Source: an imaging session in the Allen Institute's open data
# An hour with eight new pictures: visual cortex keeps its message and changes some of its messengers

One neuron in this mouse's lateral visual area barely noticed a certain photograph the first two times it came up, brightening by 2%. Twenty minutes later it brightened by about 40%, and it answered that strongly for the rest of the hour. Over the same hour a neuron in primary visual cortex lost three quarters of its response to another photograph. A quarter of the picture-driven cells changed in one of these two directions. Their gains and losses nearly cancelled, so the population average hides almost all of it.

The mouse had never seen these pictures before. It was supposed to be earning water by reporting when they changed, but it largely gave up after about 17 minutes and spent most of the hour running. The session therefore shows what excitatory neurons do with new sights in an animal that is active but mostly unrewarded.

## The circuit and the experiment

Primary visual cortex (V1) receives the eye's signals through the thalamus. The lateromedial area (LM) is one of its main targets and sends feedback in return. In both, excitatory neurons carry the output, while local inhibitory neurons, unseen here, control which of them fire.

The excitatory neurons of this five-month-old male made the calcium indicator GCaMP6f, which brightens when a cell fires. With the mouse's head held still above a running disc, a two-photon microscope followed 1,000 cells about 11 times a second: 622 in V1, at depths of 77, 175, 275 and 363 µm, and 378 in LM, at 73, 171 and 259 µm. Responses are given as percentage brightening over a cell's resting fluorescence.

The mouse had learned the task with other pictures. A picture flashed for a quarter of a second, followed by half a second of grey, and repeated until another replaced it. Licking just after the change earned water. Each of the eight pictures had about 35 such turns on the screen, and about 4% of flashes were omitted. Five minutes of grey screen came before and after the task, and a short repeated film closed the session.

The code was sparse. Of the 1,000 cells, 410 reliably brightened by more than 3% to at least one picture, and 63% of these to only one. Each picture drove 60 to 97 cells. Many of the rest could be driven by something else: about 40% of them responded reliably to the film.

## A quarter of the responding cells grow or fade

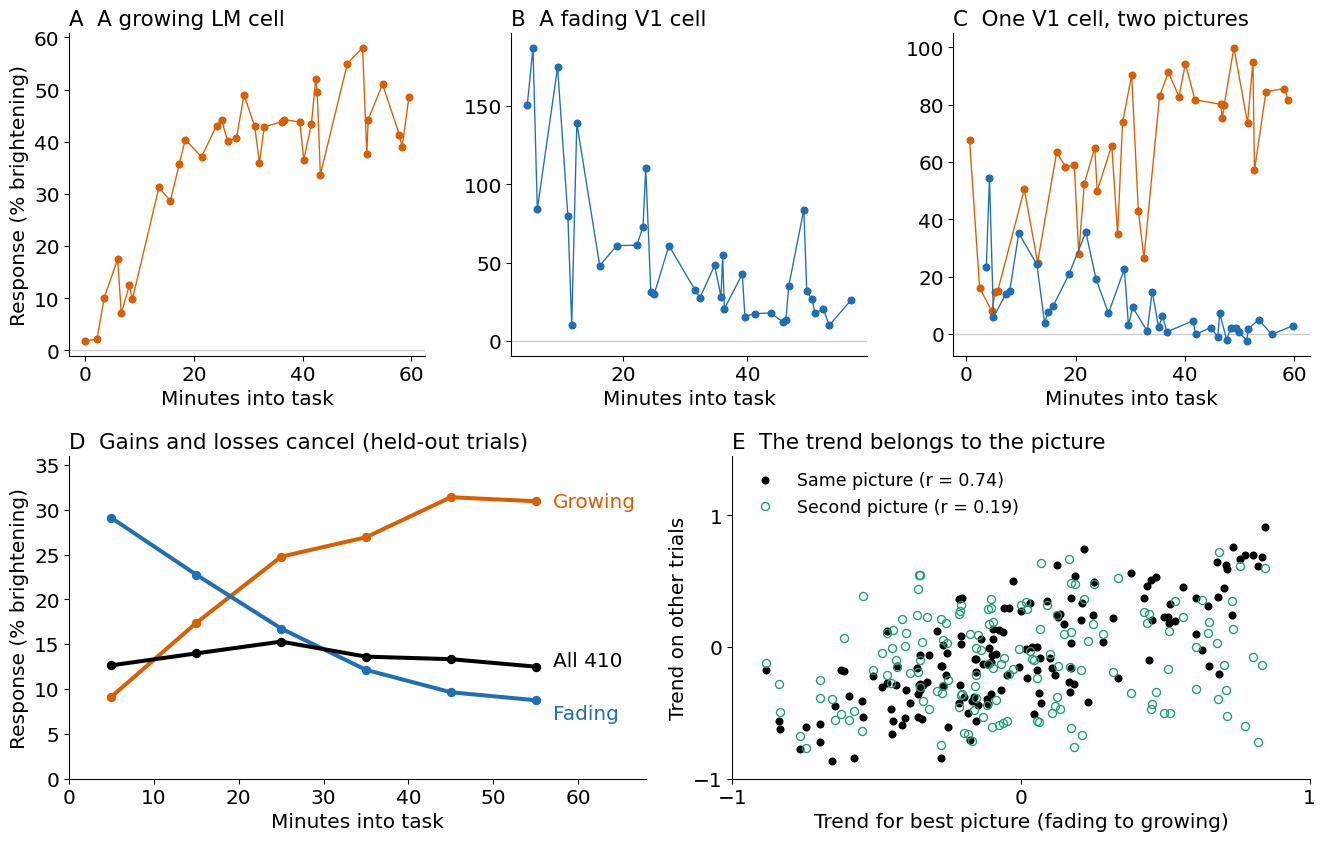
Of the 410 responding cells, 46 strengthened their response to their best picture over the hour and 55 weakened it. With the order of the turns shuffled, fewer than one cell on average showed such a trend. Both kinds occurred at all seven sites. Panels A and B show the two cells from the opening, with one dot for each turn of the picture.

The changes were large. Cells identified as growing on half of the turns rose, on the other half, from 11% in the first quarter hour to 31% in the last. Fading cells fell from 27% to 9%. Yet the average best-picture response of all 410 cells was 13.0% at the start and 12.6% at the end (panel D). The typical changing cell passed its midpoint at 21 to 22 minutes, with a wide spread: the middle half did so between about 15 and 33 minutes.

The leading cells were partly replaced. Of a picture's 20 strongest responders in the first quarter hour, 11 were still among the top 20 in the last. Two samples from the same quarter hour shared 15 to 17. Enough stayed put to preserve the message. A linear readout fitted to the first quarter hour named the picture on 97% of single flashes in the last, against 99% for a readout fitted within the same period.

The balance was not perfect. Responses to cells' less favoured pictures shrank, and the mean over all cells and pictures fell by 21%. In this task, excitatory cells are known to be less active and more selective with long-familiar pictures than with new ones (Garrett et al., 2020, eLife), so this may be the start of that process. But inferred spiking did not become concentrated in fewer cells, and the evidence for sharpening within the hour is weak.

Nor did the balance hold picture by picture. The summed response of the cells favouring a given picture ended anywhere from 38% lower to 33% higher, which argues against their competing for a fixed total. Growth and fading may instead be separate processes, with repetition weakening some synapses and strengthening others. That is a guess, since no synapses were observed.

## The change belongs to the picture more than to the cell

A neuron that became more excitable, or drifted into better focus, should respond more to everything. Mostly that did not happen. One superficial V1 cell began with similar responses to two pictures, 28% and 20%. By the last quarter hour these were 81% and 2% (panel C).

Among the 152 cells that responded to at least two pictures, the trend for the best picture repeated well on separate turns of that picture, with a correlation of 0.74. It said little about the trend for the second picture, with correlations of 0.10 to 0.19 (panel E). Neighbouring cells hardly changed together, and the same was true of cells sharing a favourite picture. Resting fluorescence fell by about 2% in growing cells and 5% in fading ones. That hints at a small optical contribution, far short of a threefold change.

The animal's state is the more serious rival, because changes in running and arousal can pass for drift in the visual code (Sadeh and Clopath, 2022, eLife). This mouse stopped working at about the time many cells were changing, and it ran somewhat faster later on. During running without licking, however, all 101 cells kept the direction of their trend. At similar speeds, 15 to 35 cm/s, growing cells still rose from 12% to 33% and fading cells fell from 30% to 10%. Both groups also kept their trends when the mouse stood still. When it collected four more rewards near the end, the cells kept their late responses and did not revert.

The eye remains an open question, because a slow change in the retinal image would also affect each picture differently. The pupil widened by roughly 30% over the hour and was poorly tracked after the first 20 minutes. Cells' sensitivity to gaze and pupil size in those early minutes did not predict which way they later went, although the pupil then varied too little for a strong test.

If the eye is not responsible, the simplest reading is that particular inputs to a cell strengthened or weakened. Over weeks, a V1 neuron's responses to different moments of a film are known to change independently (Xia et al., 2021, Nature Communications). Here something similar took tens of minutes. No familiar pictures were shown for comparison, so the session cannot say whether novelty caused it.

## The cortex reports changes that the mouse ignores

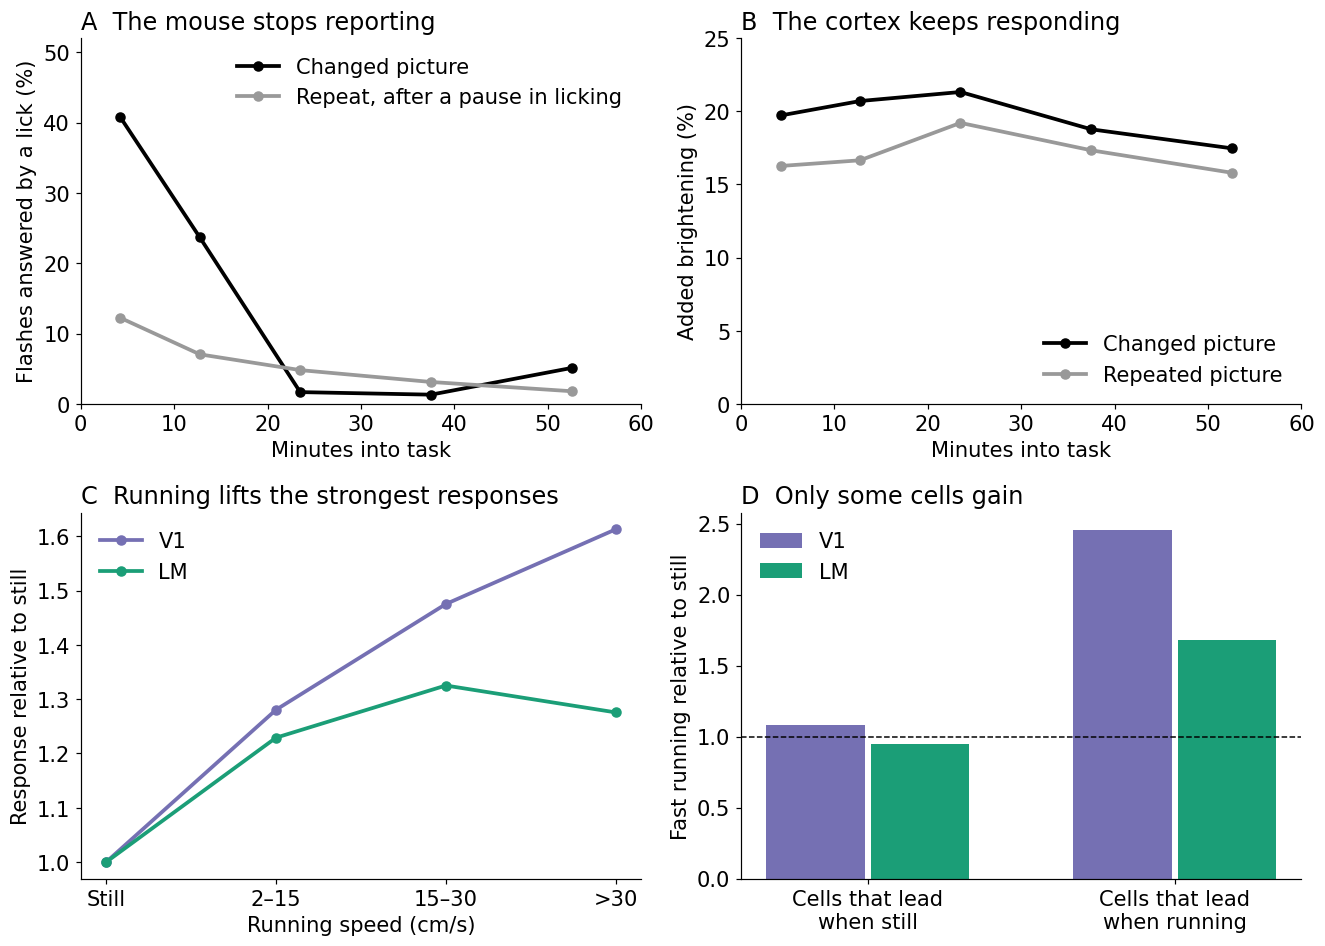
In the first 17 minutes the mouse licked for 20 of 65 picture changes (31%), against 9% of the repeats that, like changes, followed a pause in licking. Even this was poor work, and it also licked on 3 of 11 sham changes. Afterwards it still licked now and then, but for only 6 of 212 changes (3%), no more often than for repeats (panel A).

The neurons hardly registered this collapse. A cell's best picture evoked about 20% brightening on first replacing another picture, both before and after the mouse quit (panel B). Allowing for the fading glow of the preceding flash, that was 1.2 times the response to later repeats while the mouse was working and 1.1 times afterwards. Inferred spiking puts the advantage higher, at 1.6 and 1.5. During the working period, the first third of a second of response was no larger for the few reported changes than for missed ones. On late changes that drew no lick, the population still identified the new picture 97% of the time.

Some of that information reached the legs. When the running mouse let a late change pass, it slowed by 4.2 cm/s within about half a second, compared with 1.7 cm/s for a repeat. Three of the eight pictures accounted for most of this braking.

The extra response to a change was nearly gone by the third flash. It probably reflects adaptation: the inputs carrying a repeated picture weaken, and a different picture arrives through rested ones. Such a signal needs no motivation. The failure to lick probably arose beyond these two areas, where evidence is turned into action.

## Running strengthens responses and changes which cells lead

The mouse ran during about four fifths of the flashes, and in the second half of the session it alternated fast runs with brief stops. In that half, the strongest picture responses, picked with equal weight on running and standing, were 1.6 times their standing size above 30 cm/s in V1 and 1.3 times in LM (panel C). Two thirds of them shared the increase, and much of it was already present at slow speeds.

Running did not turn every cell up. Cells that answered a picture most strongly during runs gained 2.5-fold in V1 and 1.7-fold in LM, whereas those that led during stops gained almost nothing on average (panel D, measured on separate turns). Over all cells and pictures, the increase was only about 20% in V1 and 10% in LM.

The gain of the strongest responses was 2.6 at the deepest V1 site, 1.4 to 1.6 at the other three and 1.2 to 1.3 in LM. Individual cells overlapped so widely that the difference between the areas is uncertain. It agrees in direction with a survey in which running raised activity more in V1 than in higher visual areas (Christensen and Pillow, 2022, Nature Communications).

Part of the effect probably begins at the eye. Gaze shifted sideways between stops and runs, which moves picture features across receptive fields. A cell's sensitivity to eye position in the well-tracked first 20 minutes predicted how running affected it later (correlation 0.43). In that early period, flash-by-flash response strength followed running speed (0.37) and, more weakly, horizontal eye position (0.2 to 0.3). It hardly followed the pupil, which then varied little. The usual explanation for running gain within the cortex is that VIP interneurons become active and inhibit somatostatin interneurons, releasing the excitatory cells. In this mouse, whether it was running mattered more to the strongest responses than whether it was doing the task.

## Some LM cells wait for the second flash

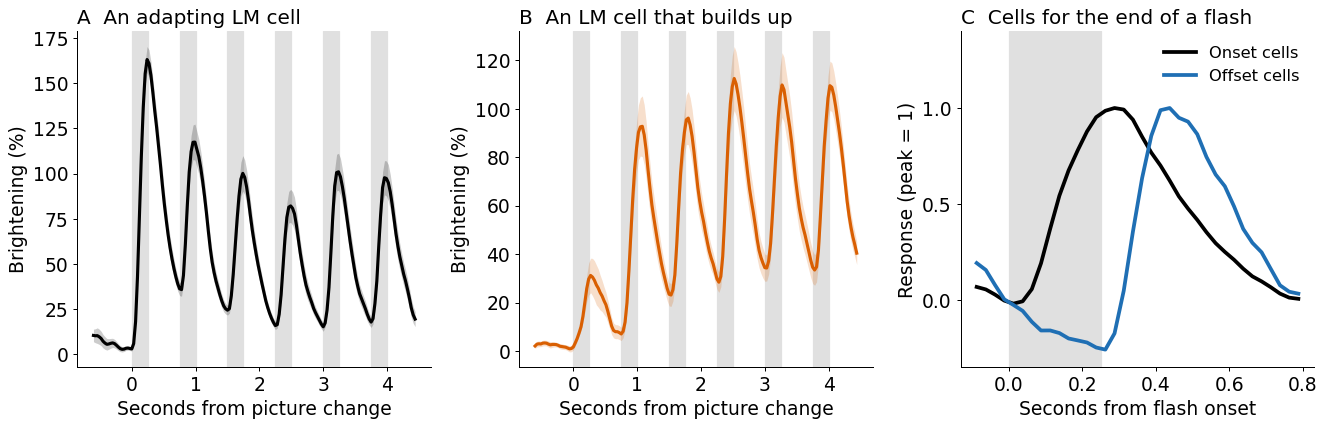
Grey bars in the figure mark flashes. Allowing again for leftover glow, adaptation was clear in about 60 cells, whose first response to a picture averaged 1.9 times their later ones (panel A). About 30 cells did the opposite. In the 15 clearest, the first response was only about 30% of the later level, and the second was already about 60%. One strong LM cell gave 22% to the first flash and 71% to the second (panel B). Others climbed for five or six flashes. Such cells could signal that a picture is still there.

Weak build-up was scattered across both areas, but the clearest cells were concentrated in one place. Eleven of the 15 lay at 171 µm in LM, where they made up 15% of the responding cells, against 1% at the other six sites. Those eleven favoured five different pictures, so they were not one ensemble counted many times.

Braking after a change does not explain them, because the first response was just as weak when the mouse kept running without licking. Calcium left from the previous flash is also unlikely to be the whole cause. After an omitted flash, which gave 1.25 seconds of grey and let the glow fade, these cells still produced about two thirds of their built-up response, more than twice their first. The adapting cells had meanwhile regained about 30% of what they had lost.

In V1, adapting and sensitizing excitatory cells are known to coexist, and their behaviour reflects the balance of input from parvalbumin and somatostatin interneurons (Heintz et al., 2022, Nature Communications). The build-up cells may be held down by inhibition that the first flash recruits strongly and that then adapts. Whether this depth of LM is generally rich in them cannot be decided from one field of view.

## Other cells mark the end of a picture

Fifty-three cells stayed quiet while a picture was on and fired once it vanished (panel C). They reached half their peak about 0.14 seconds after the flash ended, the same delay with which ordinary responses followed its start. They made up 6% of V1 cells and 3% of LM cells, and the largest group, 19, lay at 175 µm in V1.

These responses were selective. Forty of the 53 cells marked the end of just one picture, and the response disappeared when the flash was omitted. Fourteen also had an ordinary onset response to a different picture. The grey interval thus carries its own record of what was just shown.

Receptive fields offer a likely cause. When a bright patch returns to grey, that part of the screen darkens, which is a fresh stimulus for a cell that prefers dark. Rebound from inhibition could contribute. All flashes had the same length, so a very late response to onset is not strictly excluded.

## Four deep LM cells fire when the pictures stop

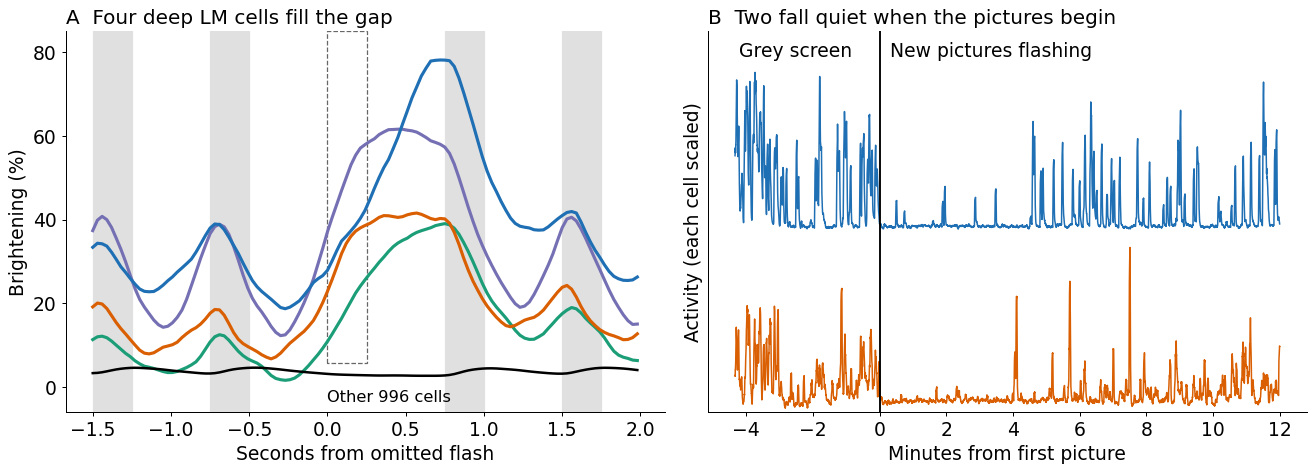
For almost every cell, an omitted flash was simply more grey. Four cells were striking exceptions, all at the deepest LM site, though one is small enough to be a dendrite. Across 202 omissions they climbed to average peaks of 39% to 78% and fell when the next picture arrived (panel A, where the dashed box marks the missing flash). No other cell rose by more than 6% to 8%.

They might look like detectors of a broken expectation, but much of their behaviour suggests something simpler. They began to rise in ordinary gaps too, about 0.3 seconds before the next flash, and each flash cut them off. They were active on the grey screen before the task had begun and less active during the film. They also depended on locomotion: their activity during omissions was two to nine times greater when the mouse ran. They behave largely like cells that are driven by running and suppressed by pictures, so that an omission gives them longer to climb. Two of them overshot, however, to about three times their grey-screen activity at similar speeds. That could be a rebound from inhibition or a real response to the missing flash.

The other two had a different peculiarity (panel B). When the new pictures began, their activity dropped to about a tenth of its grey-screen level, even comparing only periods of running. For four minutes they ignored omissions as well. They then resumed, at about the time the last of the eight pictures made its debut. The pause could reflect inhibition that is strongest while pictures are very new, or merely the start of the task. It happened once, in two cells.

Ramping between flashes is known mainly from VIP interneurons viewing familiar pictures. With new pictures it has been reported in about 0.4% of excitatory cells (Garrett et al., 2020), in line with the four in 1,000 here. What stands out is that all four shared one site. This site had larger cell bodies and more grey-screen activity than the shallower LM sites, so it may reach a deeper layer than its nominal depth suggests.

## What this session adds

Sparse picture coding, adaptation and running gain are established properties of mouse visual cortex, and this animal showed them all. Less expected is how much individual cells changed beneath a population signal that declined only modestly. Within an hour, mostly without reward, about a hundred neurons raised or lowered their response to a particular picture, typically about threefold, while the picture remained almost perfectly readable. Whether that is the first step of becoming familiar with a scene, something the cortex does with any repeated sight, or partly a change in the eye would take new and familiar pictures interleaved in the same hour, with the eye tracked throughout.

